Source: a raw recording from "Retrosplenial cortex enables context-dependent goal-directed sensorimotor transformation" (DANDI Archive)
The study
Thirsty head-fixed mice learn to lick for water within 1 s of a 3 ms whisker deflection, but only in one of two background noises, which alternate every 20 trials. Licking after a tone is always rewarded. The authors ask how context changes the flow of cortical activity from sensation to movement.

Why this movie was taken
It is one of many recordings and was not picked for what it shows. Awake female mouse RD052; left dorsal cortex through the cleared skull, widefield. GCaMP6f in layer 2/3 excitatory neurons (line inferred): brighter means more population calcium, but blood volume also alters brightness and no haemodynamic correction was applied here. Single cells are not resolved. One dF/F panel, each pixel's 25th percentile subtracted, -2.5% (black) to +4.9% (white). Anterior right, lateral up, midline along the bottom; the top right corner is outside the brain. 200 frames, 0 to 29.85 s, each averaging 15 raw frames (0.15 s); 0.8 px smoothing, enlarged 2x; pixels 27.8 µm. Brown noise (whisker not rewarded). Whisker deflections at 2.9 s (first lick ~3.4 s) and 12.1 s (~12.5 s), no water; no-stimulus trials at 18.9 and 29.2 s, no lick response. Other movements are not listed.

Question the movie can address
Does the cortical signal change around whisker deflections, licks and no-stimulus trials, and if so where and when?

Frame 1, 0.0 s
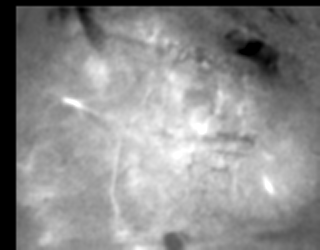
The mouse's left dorsal cortex is a sheet of connected areas, seen here through the skull: visual and retrosplenial cortex toward the back, whisker somatosensory cortex more laterally, and motor areas toward the front. Layer 2/3 excitatory cells within them admit calcium when they spike, and GCaMP6f reports the summed rise, probably including signal from their dendrites and axons. In other work, a brief whisker deflection excites primary and secondary whisker somatosensory cortex first, then whisker and tongue-jaw motor areas along with limb and trunk areas (PMC8285666). Here brown noise means that whisker deflection earns no water, so the test is whether sensory input still spreads toward movement, and what licking or no-stimulus trials add.

No deflection has come yet, but the cortex is far from a quiet floor. Nearly every area, from visual to frontal, stands about 1.5-3% above its own 25th percentile. Spontaneous activity or unlisted movement could cause this. The mouse is probably moving: fine paired light and dark lines follow the vessels, as when the brain shifts slightly under the skull, and the dark blot at the anterolateral edge lies where light outside the brain can flicker. Such a shift also changes local brightness, so part of the raised signal may not be firing.

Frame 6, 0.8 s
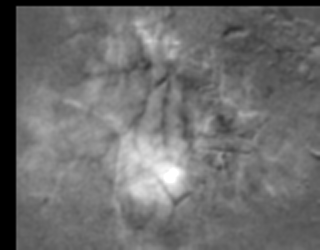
A compact area of medial central cortex, probably the limb or trunk sensorimotor region, fires strongly with no whisker deflection. It is already raised along with the rest of the sheet at 0.2 s, then separates sharply from it and exceeds the top of the scale by 0.3 s, is widest at 0.5 s, and fades until only a small anterior core is near white. A local jump within one 0.15 s sample and a fall over a few hundred milliseconds suit a synchronous burst reported by GCaMP6f, and are too abrupt and compact for blood volume alone.

The mouse has probably moved a limb or adjusted its posture. The vessel-edge pattern present at 0 s nearly vanishes at 0.2-0.3 s, then returns with light and dark partly reversed at 0.5-0.8 s, so the brain seems to shift one way and then back around the burst. No movement record confirms it, and spontaneous activity remains possible. As the patch fades, the wider cortex dims and dark vessel lines deepen lateral to it, probably from added blood absorption as well as that shift. This shows how large uncued activity can be before the 2.9 s deflection.

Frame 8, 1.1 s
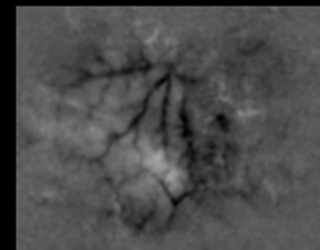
The medial sensorimotor burst is ending as blood volume probably rises in the vessels around it. The active core shrinks through 0.9 s and by 1.1 s is only two pale, adjoining spots, as expected when synchronous firing stops and GCaMP6f releases its calcium. Added haemoglobin absorbing light probably deepens the apparent fall, so the fade is not a pure readout of firing.

Over the same samples, a branching vessel tree lateral to the patch and a forked vessel at its medial edge darken steadily. The darkening is under way by 0.6 s, only about 0.3 s after the burst saturates, which is early for a response to that burst alone. The cortex was already broadly raised at 0 s, so arterioles may instead be dilating to the earlier activity, or to arousal or movement. The posterior branches darken too, so the response is wider than the patch. The paired anterolateral edges have largely gone by 0.9 s while the vessels keep darkening, so added blood now looks likelier than the brain shift I offered earlier.

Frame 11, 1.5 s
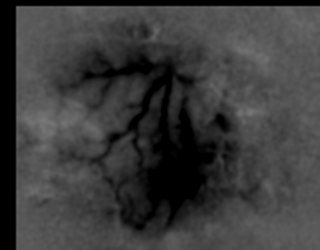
Blood is now probably flooding the cortex that fired at 0.3 s, hiding whatever its neurons are doing. The two active spots fade by 1.2 s. The vessel tree and medial fork darken and broaden through 1.4 s, then by 1.5 s the tissue between them drops below the -2.5% floor, centred on the anterior part of the burst, where activity lasted longest. A lag of about 1.2 s suits functional hyperaemia: arterioles dilate and haemoglobin absorbs more light across the capillary bed. The lateral branches, probably middle cerebral artery, darken along their length; in other work dilation spreads upstream from active tissue.

The final drop, about 1.4% in one 0.15 s sample, looks abrupt, but blood may be enough. In GFP-labelled mice of this study, where calcium cannot change the signal, cortex falls by up to about 1.2% per sample after movement and becomes just as dark, with the same blackened vessel tree. Falling calcium could add to it, and clipping at the floor sharpens its edge and hides its depth. If this undershoot outlasts the next second, it will bias responses to the 2.9 s deflection.

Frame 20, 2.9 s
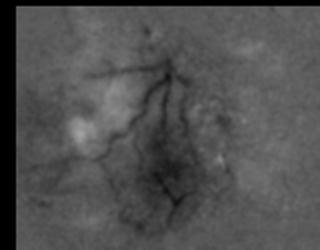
Blood volume is falling back as the next stimulus arrives, and posterolateral cortex is becoming active. The undershoot deepens and widens until about 2.0 s, 1.7 s after the burst, then lifts; by 2.9 s only a grey medial core and thinned vessel branches remain. This slow rise and fall, shared by tissue and feeding vessels, suits arterioles dilating and recovering tone. The residue still biases the medial region downward.

Posterior to the branching vessels, a compact spot emerges by 1.8-2.1 s, wanes by 2.6 s and returns at 2.7 s, so its activity starts before the deflection and is probably spontaneous. It lies behind barrel cortex, perhaps in an anterior visual or parietal area. At 2.9 s it strengthens, and a new patch appears just anterolateral to it, where barrel cortex should lie. That patch gains about 1.2% in a single sample, against slow recovery before. The abrupt, local step suits calcium better than blood draining, and its timing and place suit barrel cortex receiving thalamic input. With 0.15 s samples and ongoing activity next door, an evoked response is likely but not yet proven.

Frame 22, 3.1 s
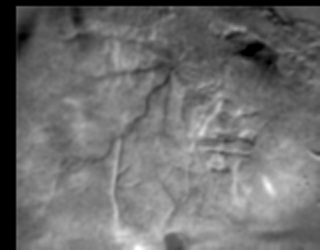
Whisker input has probably reached barrel cortex and then, almost at once, the mouse starts to move and much of its dorsal cortex brightens. At 3.0 s the barrel patch and the spot behind it strengthen slightly and neighbouring secondary whisker cortex rises, which supports a sensory response on top of the ongoing activity. In the same sample anterior medial cortex, about where whisker motor cortex lies, begins to brighten, then gains another 1.5% at 3.1 s along with much of the sheet.

The dark medial residue lifts almost completely within 0.3 s. It was already lifting by 2.7 s as blood drained, so renewed firing may speed the recovery but is not the only cause.

Light-dark edges along vessels emerge at 3.0 s and become strong by 3.1 s, so the brain has probably shifted as the mouse moved, about 0.3 s before its first lick. That could be whisking, posture or lick preparation. In a GFP-labelled mouse of this study, the same deflection and lick timing gives an equally steep anterior medial rise with the same edges and no calcium. So the broad rise cannot be taken as motor cortex firing, whereas the barrel patch, absent in the GFP controls, is safer evidence of calcium.

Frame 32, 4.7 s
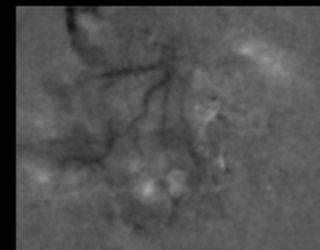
Licking is accompanied by a second sensorimotor burst, in the medial central area that fired uncued at 0.3 s. It stands out by 3.5 s, just after the first lick, builds until about 4.1 s, then shrinks by 4.7 s to two adjoining spots like those at 1.1 s. A band reaches anterolaterally from it to about where tongue and jaw somatosensory cortex lies, which climbs steadily from 3.0 to 3.9 s, as tongue and jaw feedback from licking would predict. Calcium entry sustained for most of a second suits continuing movement and its sensory feedback, probably limb or trunk as well as mouth, rather than the 3 ms deflection. Anterior medial cortex drops back by 3.5 s, in step with the strongest vessel-edge pattern, so tissue shift may explain much of its brief rise.

A speckled strip at the lateral edge is bright from 3.5 to 3.9 s but fades by 4.2 s as the remaining displacement edges disappear, so tissue shift may explain much of it. Posterior patches also brighten around 3.9 s, then fade.

The lateral vessel tree darkens from 4.2 to 4.7 s, over a second after activity spread, again suggesting hyperaemia that exaggerates the calcium decline.

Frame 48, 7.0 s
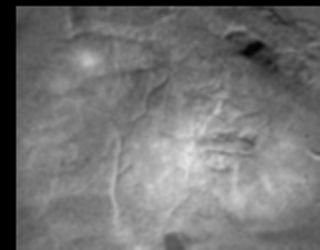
Between bouts of movement, calcium activity rises in several cortical areas without any cue. First, the lick-related burst ends: the two medial spots fade by 5.1 s and central and posterior cortex darkens broadly, about a second after the burst peaked, again suggesting hyperaemia plus falling calcium. Much of this darkening lifts by 5.4 s, quickly enough that renewed firing may be masking it, although GFP-labelled mice also brighten this fast at times; a posterior patch recovers last.

Anterior medial cortex is mildly bright at 5.4-5.8 s. An arc in posterior cortex appears at 6.2 s, and by 6.3 s it belongs to a ring through lateral, posterior and medial cortex around a dimmer centre, whose parts peak together. The lateral part fades first, leaving mainly posterior cortex at 6.6 s. Shared input to many areas fits this near-simultaneous peak better than a wave crossing the sheet. A compact lateral posterior spot, about where auditory cortex lies, then brightens from 6.8 s; the constant noise gives it no timed sound that is listed. Few displacement edges appear, so the mouse was probably still.

By 7.0 s central sensorimotor and anterior medial cortex brighten strongly, with sharp vessel edges indicating a brain shift. The mouse has probably moved spontaneously. The resemblance to 3.1 s strengthens the case that movement, including the shift itself, drove much of that widespread response.

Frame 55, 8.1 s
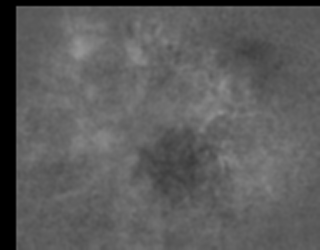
Without a whisker deflection, the mouse's cortex repeats the order seen around licking: a brief anterior medial brightening, then longer firing in medial sensorimotor cortex. The anterior signal falls by 7.4 s together with the vessel-edge pattern, so tissue shift could account for much of it and it need not be motor drive. Sensorimotor activity condenses into a compact patch that brightens as the brain settles and peaks at about 7.7 s, with a bright posterior spot inside it; that part is safely calcium. Limb or trunk feedback could explain it, although no movement record confirms that.

The speckled lateral strip peaks at 7.4 s, after the strongest displacement, but weaker vessel edges are still visible then, so shift and activity remain inseparable there.

The medial burst then collapses. It is dimmer but still broad at 7.8 s, only the posterior spot remains at 8.0 s, and by 8.1 s its footprint is darker than the surrounding cortex. Calcium clearance after synchronous firing probably explains most of the fall. The undershoot comes only about 0.5 s after the peak, without the marked vessel-tree darkening seen at 1.4 s, so post-burst inhibition or reduced firing becomes plausible alongside early capillary hyperaemia.

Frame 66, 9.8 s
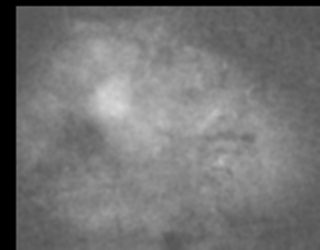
The mouse's cortex moves from quiet to widespread activity with no cue, and barrel cortex or its close neighbour becomes its strongest focus. The medial sensorimotor undershoot deepens at 8.4-8.6 s as central and posterior cortex also dims, then mostly lifts by 9.2 s. It bottoms about 0.8 s after the burst, sooner than the 1.7 s seen earlier, and the lateral vessel tree barely darkens with it. That favours reduced firing, perhaps a network-wide lull, although GFP-labelled mice of this study also show diffuse dips without dark vessels, so capillary blood is not excluded.

A posterolateral patch, about where barrel cortex lies, brightens at 8.7 s while the medial area is still dark. By 9.4 s activity spans an arc from lateral to anterior medial cortex, and by 9.8 s the patch is far brighter while most of the sheet is raised. Spontaneous whisking could drive this, and fine anterior vessel edges hint at slight brain motion; an internal wave is also possible. Such strong uncued firing means the 2.9 s response there cannot be attributed to the deflection from this single trial.

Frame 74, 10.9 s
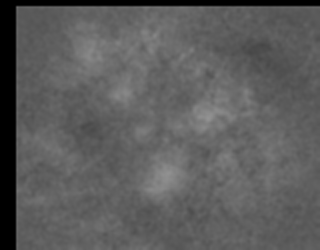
The mouse's cortex hands its activity from the probable whisker area to medial sensorimotor cortex, again without a cue. The posterolateral patch is already fading at 9.9 s. By 10.2 s it no longer stands out, while anterior medial and central cortex are raised and vessel edges sharpen, so the mouse has probably moved. Activity then narrows to the medial area, which reaches the top of the scale at 10.5 s, with a weaker focus anterolateral to it. This third broad-then-focal sequence fits movement followed by limb or trunk feedback; whisking may have come first, but that is a guess.

The burst collapses by 10.8 s, as fast as GCaMP6f allows once synchronous firing stops, and before clear vessel darkening. By 10.9 s only faint foci remain in medial, anterolateral and probable whisker cortex.

The lateral strip brightens alongside the displacement edges this time and lingers briefly at 10.4 s, so tissue shift and orofacial activity remain hard to separate.

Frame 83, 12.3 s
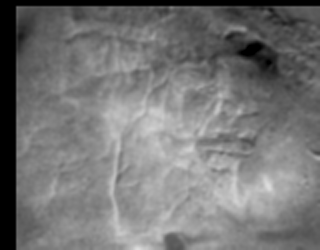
Posterior cortex and barrel cortex were already firing before this second deflection, which then is followed by movement and a broad rise. As the medial burst disappears by 11.1 s, separate foci wax and wane: a lateral posterior spot, about where auditory cortex lies, from 11.3 s and strongest at 11.6 s; posterior, probably visual, cortex at 11.7 s; and a patch at the expected place of barrel cortex that appears at 11.7 s, is clear by 11.8 s and keeps growing through 12.0 s to a peak at 12.2 s. With few displacement edges before then, the early part suits spontaneous activity in a fairly still mouse. The 12.0 s sample may just include the 12.1 s deflection and the 12.2 s sample follows it, so whisker input probably adds to the final steps, but they continue a rise that was already under way.

Faint vessel edges appear at 12.2 s. By 12.3 s most of the sheet is raised, with foci in central and anterior medial, probably motor, cortex, and the edges are strong, so the brain has probably shifted about 0.2 s before the first lick. As at 3.1 s, whisker input, lick preparation and body movement overlap. The repeat links deflection to movement more firmly, but the shift makes the widespread brightness only partly trustworthy as calcium.

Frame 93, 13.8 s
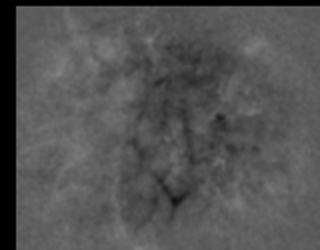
Medial sensorimotor cortex fires one of its strongest bursts just after licking begins, then falls silent and its blood supply probably responds. Anterior medial cortex has already dimmed by 12.6 s along with the vessel-edge pattern, as the medial area begins to brighten; by 12.9-13.1 s a wide core exceeds the top of the scale, about 0.5 s after the first lick and 1 s after the deflection. Clipping hides its true height, and the 0.3-0.6 s burst saturated a wider area. The burst grows while the displacement edges fade, so tissue shift cannot explain it. Its timing suits limb or trunk feedback during movement better than the 3 ms whisker input, and similar uncued bursts agree. Tongue and jaw somatosensory cortex also climbs to about 2% by 12.9-13.1 s, as licking would predict.

The speckled lateral strip peaks at about 12.8 s and weakens as displacement settles, so its source remains uncertain.

By 13.4 s the burst has collapsed, before the vessels clearly darken, so ending calcium entry probably dominates. Between 13.5 and 13.8 s the medial fork and lateral tree darken, along with tissue well beyond the burst. This suits hyperaemia after the broader activation, added to falling calcium.

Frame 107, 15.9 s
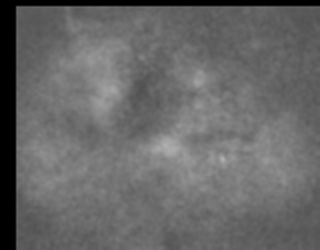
Sensorimotor cortex goes through a deep undershoot while posterior cortex stays active beside it. The vessels lead: the medial fork and lateral tree darken most sharply at 14.0-14.1 s, then by 14.3-14.4 s they merge into a broad dark zone with a firm posterior border that lasts to about 14.9 s. That lag, about 1.2-1.4 s after the 13.1 s burst, suits arteriolar dilation followed by capillary filling. The border looks more like the edge of a cortical area than of a vessel territory, so reduced firing may contribute, and neighbouring posterior activity sharpens it.

Posterior, probably visual, cortex is active from 14.4 s to 15.5 s. At 15.3 s barrel cortex or its close neighbour fires abruptly, gaining about 2.7% in one sample and standing out sharply against the dark zone; a local step so steep suits synchronous firing and far exceeds anything blood or movement does in the GFP-labelled mice. It stays high at 15.5 s, visual cortex lights up broadly at 15.8 s, and by 15.9 s a medial sensorimotor focus and anterior medial cortex rise. With no cue and few displacement edges, this suits spontaneous activity in a fairly still mouse, perhaps spreading forward, although separate events are possible. Residual blood may still mask central activity.

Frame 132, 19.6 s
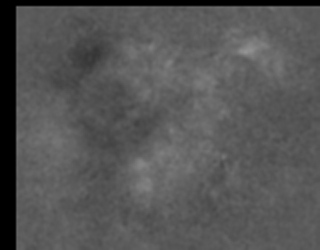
The mouse's cortex shifts activity from barrel cortex to medial sensorimotor cortex again, this time around a trial with no whisker deflection. The central undershoot has largely lifted by about 16.0 s, as vessels probably regain tone and firing resumes, and a modest medial focus persists. A barrel patch is strongest at 18.0 s, joined to a second focus at the lateral border of the medial area, and weakens slowly through 18.8 s. The medial area strengthens from 18.9 s, the trial time itself, peaks at 19.2 s and by 19.6 s has shrunk to two weak spots.

The order resembles 9.8-10.5 s, so it needs neither whisker input nor licking. Few displacement edges appear and anterior medial cortex stays low, unlike around the licks. That weakens my reading of every medial burst as limb or trunk feedback; an internally generated wave is at least as plausible, although small movements could be missed.

From 19.1 s a lateral posterior area, nearer auditory and secondary whisker cortex than the barrel patch, turns dark, from reduced firing or blood. A small anterolateral spot strengthens by 19.6 s. It sits exactly where the dark edge-of-brain blot appears during brain shifts, so it more likely reflects tissue position or stray light than firing.

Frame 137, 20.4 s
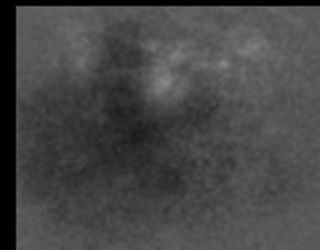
Much of central and posterior cortex enters a lull, while small lateral areas keep firing about a second after the no-stimulus trial. The last two medial spots vanish by 19.8 s as central lateral cortex brightens, then that activity shrinks too. Darkness spreads from central and medial cortex at 20.0-20.1 s into posterior cortex by 20.4 s. Its borders shift within single 0.15 s samples and the vessel tree does not darken, so reduced firing probably contributes. Blood is not excluded, because GFP-labelled mice of this study also show broad, shifting dips without dark vessels; hyperaemia after the 19.2 s burst could deepen the medial part.

The dark lateral posterior area, near auditory and secondary whisker cortex, has become faintly bright by 20.1 s, so whatever dimmed it was brief.

The anterolateral spot at the brain edge persists to 20.1 s, then weakens. By 20.4 s a compact central lateral focus emerges abruptly, between barrel cortex and tongue-jaw cortex, perhaps in a face region of somatosensory cortex. With few displacement edges and no lick response, this again suits spontaneous activity, though small facial movements could be missed.

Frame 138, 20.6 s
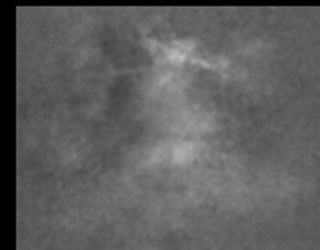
The lull breaks abruptly as somatosensory and medial sensorimotor cortex fire, with no cue or lick response. Within about one 0.15 s sample, the compact central lateral focus loses its sharp peak and activity forms a band from the lateral strip to the medial area, where a new focus appears in tissue that was dark at 20.4 s. Posterior cortex also recovers partly. The medial focus gains about 2% in that sample, more than any comparable step in the GFP-labelled mice, so the band is probably calcium. It does not settle whether the lull itself was reduced firing or blood, since renewed firing can override either.

The lateral focus came first, so activity may have spread medially through horizontal cortical connections, but near-simultaneous thalamic or arousal drive would look similar at this sampling rate. A zone just posterior to the band stays dim, so the recovery is uneven.

The lateral strip also brightens, but a narrow streak there follows a vessel, so slight brain shift from a small facial movement may contribute.

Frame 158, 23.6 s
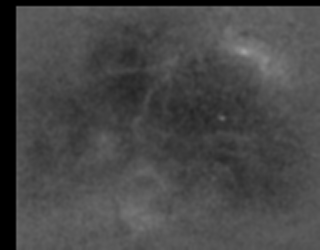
The mouse's cortex passes activity from posterior to medial sensorimotor areas with no cue, then much of it dims. The somatosensory band has broken up by 21.0 s. A lateral posterior patch, near auditory and secondary whisker cortex, is active from 21.3 to 21.8 s. By 22.1 s posterior, probably visual, cortex is broadly raised, along with a short focus in lateral medial sensorimotor cortex and anterior medial cortex. At 22.5 s the visual patch has a firm anterior edge, suggesting an area border. By 22.7 s it has gone and medial sensorimotor cortex fires instead, peaking at 22.8 s with a lateral streak along a vessel, and lasting as a fading patch to about 23.1 s. This burst needs no cue, lick or strong displacement, so it is probably spontaneous or tied to a small movement.

Between 23.1 and 23.6 s central, lateral and anterior medial cortex dim together, while the lateral vessel tree stays lighter than the tissue around it. Surface arterioles are therefore not dilated, which leaves room for a network-wide drop in firing, but GFP-labelled mice of this study can also look dim with pale vessels. The anterolateral spot at the brain edge is bright at 21.0 s, gone by 22.1 s and back from 22.8 s, more like small changes of head or brain position than cortical firing.

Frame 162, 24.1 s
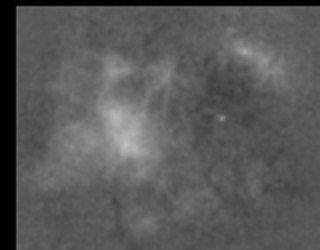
The lull breaks first in posterior and lateral cortex, with no cue, as separate cell populations resume firing one after another. A patch just posterior to the branching vessels brightens at 23.7 s. By 23.9 s activity lies in two places, a compact central lateral focus and posterior, probably visual, cortex. The lateral focus has largely faded by 24.0 s as posterior activity broadens. By 24.1 s the tissue behind the vessels is firing strongly, with an arm curving laterally around a dimmer hollow. Such stepping within 0.15 s samples suits calcium, not blood, and looks more like sequential events than one smooth wave.

This elongated patch lies posteromedial to the expected place of barrel cortex, so it is probably parietal or trunk somatosensory cortex, distinct from the barrel patches at 9.8 and 18.0 s. Few displacement edges appear, so the mouse was probably fairly still.

The anterolateral spot at the brain edge stays almost unchanged while every cortical area nearby switches on and off. That independence suits tissue position or stray light better than firing.

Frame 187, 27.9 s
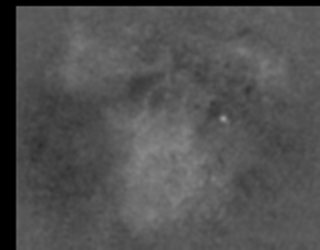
The mouse's cortex alternates between posterior, lateral and sensorimotor activity, with no cue. From the patch behind the vessels, activity spreads at 24.5 s into a band from lateral to medial cortex and becomes a medial sensorimotor burst at 24.6 s that fades by 24.9 s. By 25.4 s posterior cortex is dim, and at 26.1 s scattered lateral foci appear. At 26.4 s lateral somatosensory cortex, between barrel and tongue-jaw areas, flashes up by over 2% for essentially one sample, a brief synchronous volley that blood could not follow. Visual and medial posterior, probably retrosplenial, cortex are active from 26.3 to 27.3 s while the medial sensorimotor area is dark. Frontal cortex joins briefly at 27.5 s, and by 27.9 s the pattern has reversed, with sensorimotor cortex active and posterior cortex dark. Such opposed activity suits separate, internally coupled networks taking turns, probably through long-range cortical or thalamic connections. Blood drained from one area would not produce the repeated switching, although hyperaemia may deepen the dark posterior zone at 27.9 s.

The anterolateral spot at the brain edge disappears at 24.6-24.9 s, returns by 25.2 s, and fades again from 27.6 s. A weak displacement pattern accompanies its first disappearance, so small movements probably explain it better than calcium.

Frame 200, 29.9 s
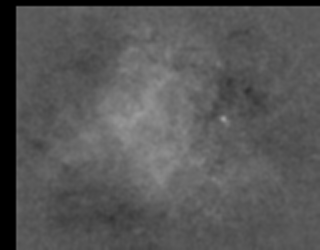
The mouse's cortex falls into another brief lull, then recovers before the second no-stimulus trial, so the 29.2 s trial time sets off nothing distinct. Medial sensorimotor activity shrinks at 28.2 s, and by 28.5 s most of the sheet is dim. By 28.8 s two foci fire together, one just behind the branching vessels and one in medial sensorimotor cortex, with posterior cortex raised between and behind them. At 29.3 s this is only broader and weaker. The patch behind the vessels strengthens again at 29.6 s, then activity shifts into a central band by 29.9 s, while medial posterior, perhaps retrosplenial, cortex dims. Few displacement edges and no lick response suit spontaneous activity.

This co-activity shows that the alternation I described at 27.9 s is not strict.

Across the movie, both deflections precede broad activity, brain shift and a medial burst around licking, while neither no-stimulus trial shows that combination. Similar uncued bursts and only two trials of each kind leave whisker-evoked spread unproven, with movement and internal state probably contributing heavily.

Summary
Dorsal cortex is a sheet of linked sensory and motor areas. Calcium entry during firing raises GCaMP6f signal within a sample or two, while blood volume usually changes more slowly. The sheet was never at a steady baseline. Medial sensorimotor cortex, probably limb or trunk, burst uncued at 0.3 s, and vessels and tissue then darkened until about 2.0 s, suggesting hyperaemia.

After the 2.9 s deflection, probable barrel cortex strengthened, the sheet brightened with brain shift by 3.1 s, and the medial area fired from 3.5 to about 4.1 s during licking, with tongue-jaw somatosensory cortex rising beside it. The 12.1 s deflection gave a similar order: barrel peak at 12.2 s, broad rise at 12.3 s, medial peak at 12.9-13.1 s, then undershoot, deepest at about 14.3 s.

Medial bursts also came without deflection at 7.7, 10.5, 19.2, 22.8 and 24.6 s. In between, posterior, lateral and sensorimotor areas took turns, with lulls near 20.4, 23.6 and 28.5 s. Movement and internal state probably drove much of this.

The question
Partly. Around both deflections the signal changes: barrel cortex strengthens (2.9-3.0 s; 12.0-12.2 s, on a rise that began at 11.7 s), then anterior medial and much of dorsal cortex (3.1, 12.3 s), then medial sensorimotor cortex after the first lick (3.5-4.1, 12.6-13.1 s). The barrel patch and the compact medial bursts exceed anything local in two GFP-labelled mice of this study, so they are probably calcium. The broad anterior rise does not: with a deflection and lick, GFP signal rises as steeply there, with the same vessel edges. Brain shift appears 0.2-0.4 s before each first lick, so sensory input, lick preparation, body movement and artefact overlap.

No-stimulus trials lack this combination. The medial burst at 19.2 s resembles uncued ones, and 29.3 s shows nothing distinct. Two trials of each kind, strong spontaneous activity, no haemodynamic correction and a single context leave whisker-evoked spread unproven, and context effects cannot be addressed.

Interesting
1. Medial bursts leave two kinds of undershoot: a slow one with vessel darkening (about 1.2-1.7 s after the 0.3 and 13.1 s bursts) and a quicker one nearly without it (0.8 s, at 8.4-8.6 s). Blood probably dominates the first, which GFP-labelled mice reproduce; reduced firing may add to the second, but GFP signal also dips diffusely without dark vessels. Low to moderate confidence. Test with isosbestic or reflectance correction and local electrode recordings.

2. Barrel peaks led medial bursts twice without a cue, by about 0.8 and 1.2 s (9.8 to 10.5 s, 18.0 to 19.2 s), and by about 1 s after both deflections. Whisking followed by body movement, or an internal wave, could produce this. Low confidence: other barrel activity, as at 15.3 s, led to no strong medial burst. Test by aligning many events to whisker and body video, and by silencing barrel cortex.

3. Lulls end abruptly, from small lateral or posterior foci (20.4-20.6, 23.6-24.1 s). The resumption is probably calcium. Cortex may be slipping into synchronised, low-arousal pauses, but whether firing or blood makes the lulls is open, and the arousal link is a guess. Test with pupil tracking, reflectance imaging and multi-site local field potentials.

